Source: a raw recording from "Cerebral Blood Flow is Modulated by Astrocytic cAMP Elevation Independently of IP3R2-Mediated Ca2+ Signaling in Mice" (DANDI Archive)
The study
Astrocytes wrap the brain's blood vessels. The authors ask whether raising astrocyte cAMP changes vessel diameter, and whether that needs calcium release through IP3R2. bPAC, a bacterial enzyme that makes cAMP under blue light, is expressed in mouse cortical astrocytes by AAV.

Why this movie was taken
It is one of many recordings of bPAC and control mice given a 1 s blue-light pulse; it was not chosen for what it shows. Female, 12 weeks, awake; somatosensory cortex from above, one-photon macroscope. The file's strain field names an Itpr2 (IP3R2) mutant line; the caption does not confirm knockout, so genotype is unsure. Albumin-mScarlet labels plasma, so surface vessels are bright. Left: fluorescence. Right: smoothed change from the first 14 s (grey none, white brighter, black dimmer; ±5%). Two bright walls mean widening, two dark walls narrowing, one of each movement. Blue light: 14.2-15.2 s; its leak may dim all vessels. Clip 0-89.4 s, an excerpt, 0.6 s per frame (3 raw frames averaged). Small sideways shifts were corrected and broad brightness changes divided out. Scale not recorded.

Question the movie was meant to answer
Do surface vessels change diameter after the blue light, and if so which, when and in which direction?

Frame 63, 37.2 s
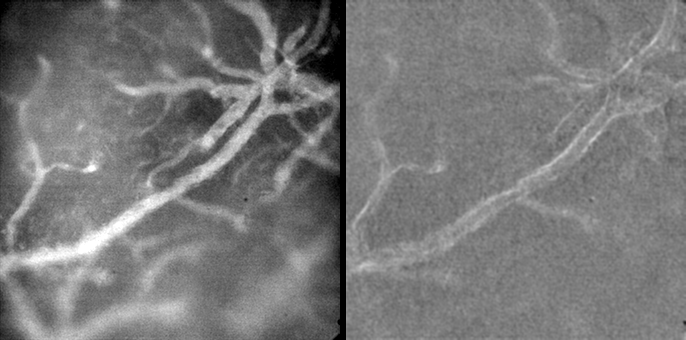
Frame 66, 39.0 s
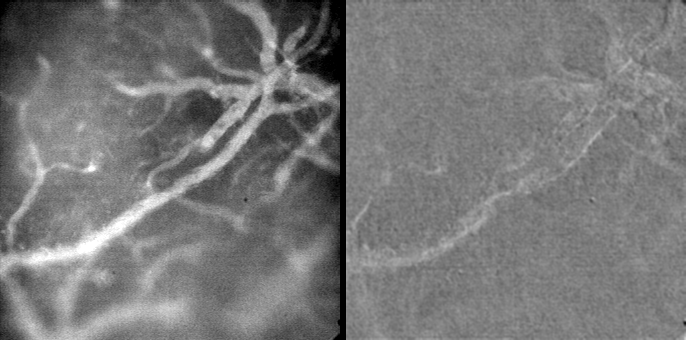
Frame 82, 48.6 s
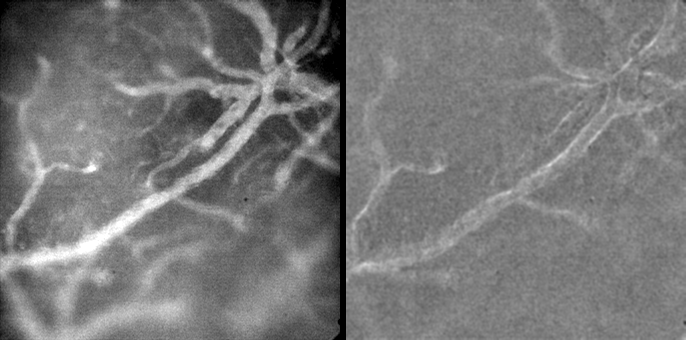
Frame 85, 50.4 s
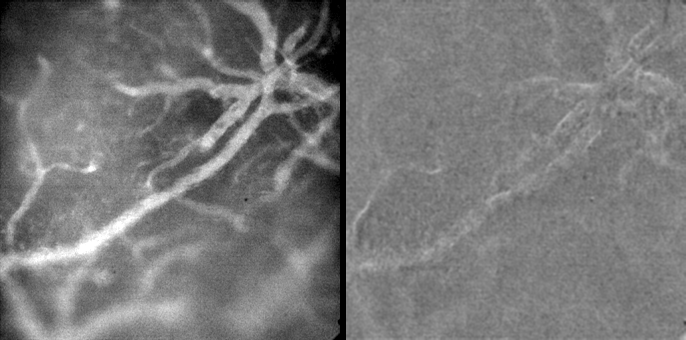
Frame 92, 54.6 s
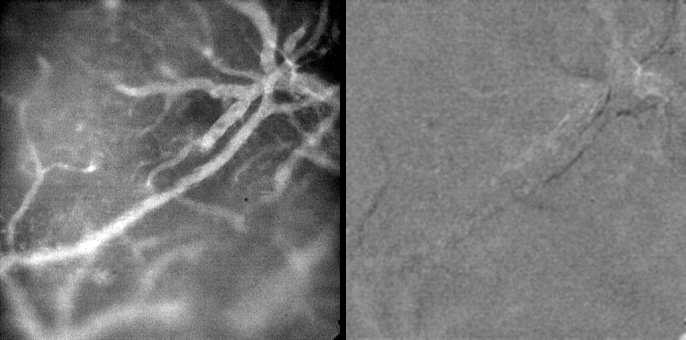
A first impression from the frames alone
The connected, probably arterial tree dilates slowly and transiently after the blue light. Seen: paired bright walls at 37.2-37.8 and 48.6 s, with side branch, forked vessel and hub branches brighter together. Measurements in the notes put the trunk above rest in every frame from 31 to 53 s, by about 8% on average, weaker until about 75 s. Nothing in the 14 s baseline matches it. Inference: smooth muscle relaxed with a delay of about 17 s, and astrocytic cAMP is one candidate. The delay is striking for a 1 s pulse, since cAMP should rise sooner, so a slow downstream step, a metabolic signal or arousal would be needed.

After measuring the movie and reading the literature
Brain arteries widen late after brief blue light
In one mouse whose astrocytes make the messenger cAMP under blue light, some brain-surface vessels, probably arteries, widened by about 8% starting some 17 seconds after a one-second pulse and narrowed again within about a minute, and a second recording from that mouse did nearly the same, though the cause is untested.

What cannot be tested comes first: there is no unlit trial of this mouse, no record of running or pupil, no cAMP signal and no confirmed genotype. The cause is therefore inferred. The widening itself is measured.

Counted automatically, 6 of 17 vessel segments here were at least 4% wider at 31-53 s than before the light. In a second field of the same mouse it was again 6 of 17. In two other bPAC mice it was 0 of 27, and in two controls 0 of 28. By hand, 6 of 11 vessels widened, the trunk by about 7% and the fork stem by 9%. The pooled responding vessels stayed above rest from 30.6 to 54 s, peaked at 37.8 s and lost half by 62.4 s.

The first description needs changes. The widening comes in bursts and dips below rest at 54.6 s; small peaks appear soon after the light. The side branch brightens in step with the trunk but does not widen. A smooth vessel beside the trunk widens later, by about 5%, without bursts. That suggests artery and vein, but flow was not seen, and baseline fluctuation did not predict which segments responded.

The repeat is the best evidence. The second field rose by half at 34.2 s and peaked at 39.6 s. The unselected median traces correlate at 0.73, but only just beyond chance (p=0.048); hand-picked vessels give 0.85. It is still one animal. Another bPAC mouse widened early, and a control artery jumped 14.8% at light onset and recovered in seconds, like a startle.

Arousal is the main rival. Image jitter was about three times baseline during the dilation in this movie, though unchanged in the second recording, and spontaneous flares can last about 80 s. I put light-made cAMP at about 0.5 and arousal or spontaneous flare at 0.35. The delay needs no unusual step: PKA driven by a related cyclase peaked after about two minutes.

Could processing have made it? Averaging three raw frames cannot create a 20 s widening. Dividing out broad brightness leaves width unchanged in the gain and offset test, and shift or blur gave at most 1.9%. One-photon projection can blur deep vessels, as in the side branch. The excerpt does limit the claim: only 14 s of baseline, and 450 of 1600 raw frames, so slow spontaneous episodes outside it are unseen.

The nearest paper opened, PMC10487464, used the same awake imaging with a calcium pathway and found no dilation. The source paper's title already states that astrocytic cAMP modulates blood flow; it could not be opened. What may be left is the latency and its variation between mice.

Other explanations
1. Arousal, movement or a spontaneous vasomotion flare, 0.35. For: awake; 14 s baseline; jitter about three times baseline at 31-53 s in this movie; flares last 83±83 s (PMC12361817); no behaviour record. Against: in the second recording the same time course came with no rise in jitter; no sustained rise in controls.
2. Startle by or sight of the light, 0.05 for the late rise. For: a control shows it, 5 of 13 segments at 16-19 s (rec_16130385), artery +14.8% at 15.6 s. Against: over by about 19 s.
3. Direct photodilation without opsin (PMC5290324), 0.05. For: blue light dilates arterioles, not veins. Against: 0 of 28 control segments; dose unknown.
4. Optics or processing, 0.03. See full report. For: sharpness up 4%, vessels brighten slowly in controls too. Against: selective, reversible, and too large for tested blur or shift.
5. Fast bursts locked to the pulse: not supported, r=0.12, p=0.32.

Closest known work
Source paper, Vittani et al. 2024 (not found in the collection, not opened): same data and question, known by title only.
Nearest paper opened: PMC10487464 (passages read): same Alb-mScarlet, thinned-skull macroscope and blue LED in awake mice; but the Gq/Ca2+ pathway, and no light-evoked dilation. What differs here is the cAMP enzyme and a late dilation.
PMC5290324 (passages read): blue light alone dilates arterioles, not veins; anaesthetised, no opsin.
PMC12361817 (passages read): spontaneous vasomotion flares of about 80 s in awake mice; no cAMP.
PMC6981284 (passages read): astrocytic cAMP peaks about 33 s into sustained noradrenaline-axon stimulation; no vessels measured.
PMC8522238 (passages read): bPAC current kinetics and slow PKA for a related cyclase, in cultured neurons.
Left as possibly new, if absent from the source paper: the 17-25 s latency and its difference between mice.

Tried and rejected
Side-branch FWHM (no widening; brightness rises instead). Whole-vessel brightening as a cross-movie measure: rises in controls too, so not specific. Bursts locked to the pulse (p=0.32). Sliding-window null had its first column offset wrongly; recomputed in a check. Hand-picked pooling risked selection, so vessels were recounted automatically. Baseline fluctuation as an arterial marker: no correlation with response. rec_16130364 'br2' too noisy. Frame difference as a movement proxy was weak (1.60 against 1.42); the jitter measure in a check replaced it and did show more movement in this movie. In the second recording three hand-traced vessels did not respond (-1.3, -0.2 and +0.3 or +0.4%).

